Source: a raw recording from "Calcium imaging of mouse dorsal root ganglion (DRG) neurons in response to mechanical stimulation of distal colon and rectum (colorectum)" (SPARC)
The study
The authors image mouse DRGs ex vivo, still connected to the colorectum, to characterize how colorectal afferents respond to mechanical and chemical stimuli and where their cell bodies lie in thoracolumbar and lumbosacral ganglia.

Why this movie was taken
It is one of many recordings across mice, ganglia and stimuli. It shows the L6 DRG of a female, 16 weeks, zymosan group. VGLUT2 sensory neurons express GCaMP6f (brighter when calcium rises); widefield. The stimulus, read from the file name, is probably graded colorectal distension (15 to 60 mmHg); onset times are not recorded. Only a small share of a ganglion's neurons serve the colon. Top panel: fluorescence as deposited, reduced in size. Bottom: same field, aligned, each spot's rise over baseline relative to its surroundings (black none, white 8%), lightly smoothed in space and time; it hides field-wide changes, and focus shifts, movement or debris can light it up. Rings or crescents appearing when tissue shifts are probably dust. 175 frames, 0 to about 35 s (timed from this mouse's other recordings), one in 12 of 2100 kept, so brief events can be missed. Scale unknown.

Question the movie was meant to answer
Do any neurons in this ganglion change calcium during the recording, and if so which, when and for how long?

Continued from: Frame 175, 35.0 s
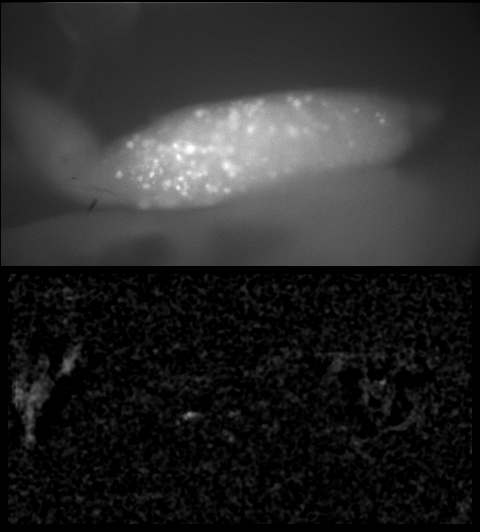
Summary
L6 somata report spikes arriving from peripheral endings: calcium enters, GCaMP6f brightens, and it fades as calcium is cleared. The ganglion was pulled four times, from about 5.8 to 10.5, 12.2 to 17.1, 18.6 to 23.5 and 25.0 to 30.1 s, each pull larger than the last. This matches published distension in 5 s steps of 15, 30, 45 and 60 mmHg (PMC6513768); pressure was not recorded here, so it is inference. About twenty neurons, mostly at the blunt end, raised their calcium with the pulls, held it for seconds and cleared it in about a second after each release. One neuron near the lower edge fired in bouts that ignored the pulls.

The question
Yes. In the first pull 21 soma-sized spots rose by more than 3%, against one in an unstimulated comparison, although the ganglion moved by less than 1% of its length. Compare 5.8 and 6.8 s. Focus is not the main cause: many responders rose alike while displacement grew about tenfold, each adapted at its own rate, and at 30.2 s they stayed bright after the ganglion had covered two thirds of its return. In a recording of the same ganglion under luminal flow, several of these somata faded within seconds while the displacement held for over 20 s. Focus did change in the later pulls, so amplitudes there, and the crowded somata, are less certain.

The lower-edge neuron rose at 12.7 s, held to 20.5 s and fell to about a quarter by 22.6 s. It rose again from 23.0 to about 24.5 s, and a third time at 31.4 to 34 s. In a second distension recording it showed no clear response, and under flow it became active before the tissue moved, so it is probably not a distension responder. Brief events may be missed, and colonic innervation of any one cell is not shown.

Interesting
1. Responders differed. One strong blunt-end neuron added about 14, 7, 4 and 1% in the four pulls, another stayed near 7 to 10%, and an upper-edge neuron was nearly absent in the first pull and added 7 to 8% in the rest; a second distension recording showed the same for the first and last. Adaptation and different thresholds are likely, with blur an alternative in the last pull. In earlier work high-threshold muscular afferents cluster caudally in L6 (PMC6513768), but orientation is unknown here. Steps in random order with longer rests would separate adaptation from threshold.

2. The lower-edge neuron could be spontaneously active, perhaps sensitized by zymosan, or serve another organ. I am fairly sure of its bouts, but not of their cause. Long unstimulated recordings in zymosan and saline mice, with retrograde tracing from the colon, would test this.

3. One mid-ganglion soma was bright at rest and faded from about 6 to 10.5 s, after the first pull began; under flow it also faded as the stimulus began. Stimulation might silence it, or both could be chance endings of ongoing activity. Confidence is low; repeated stimuli timed against its firing would tell.

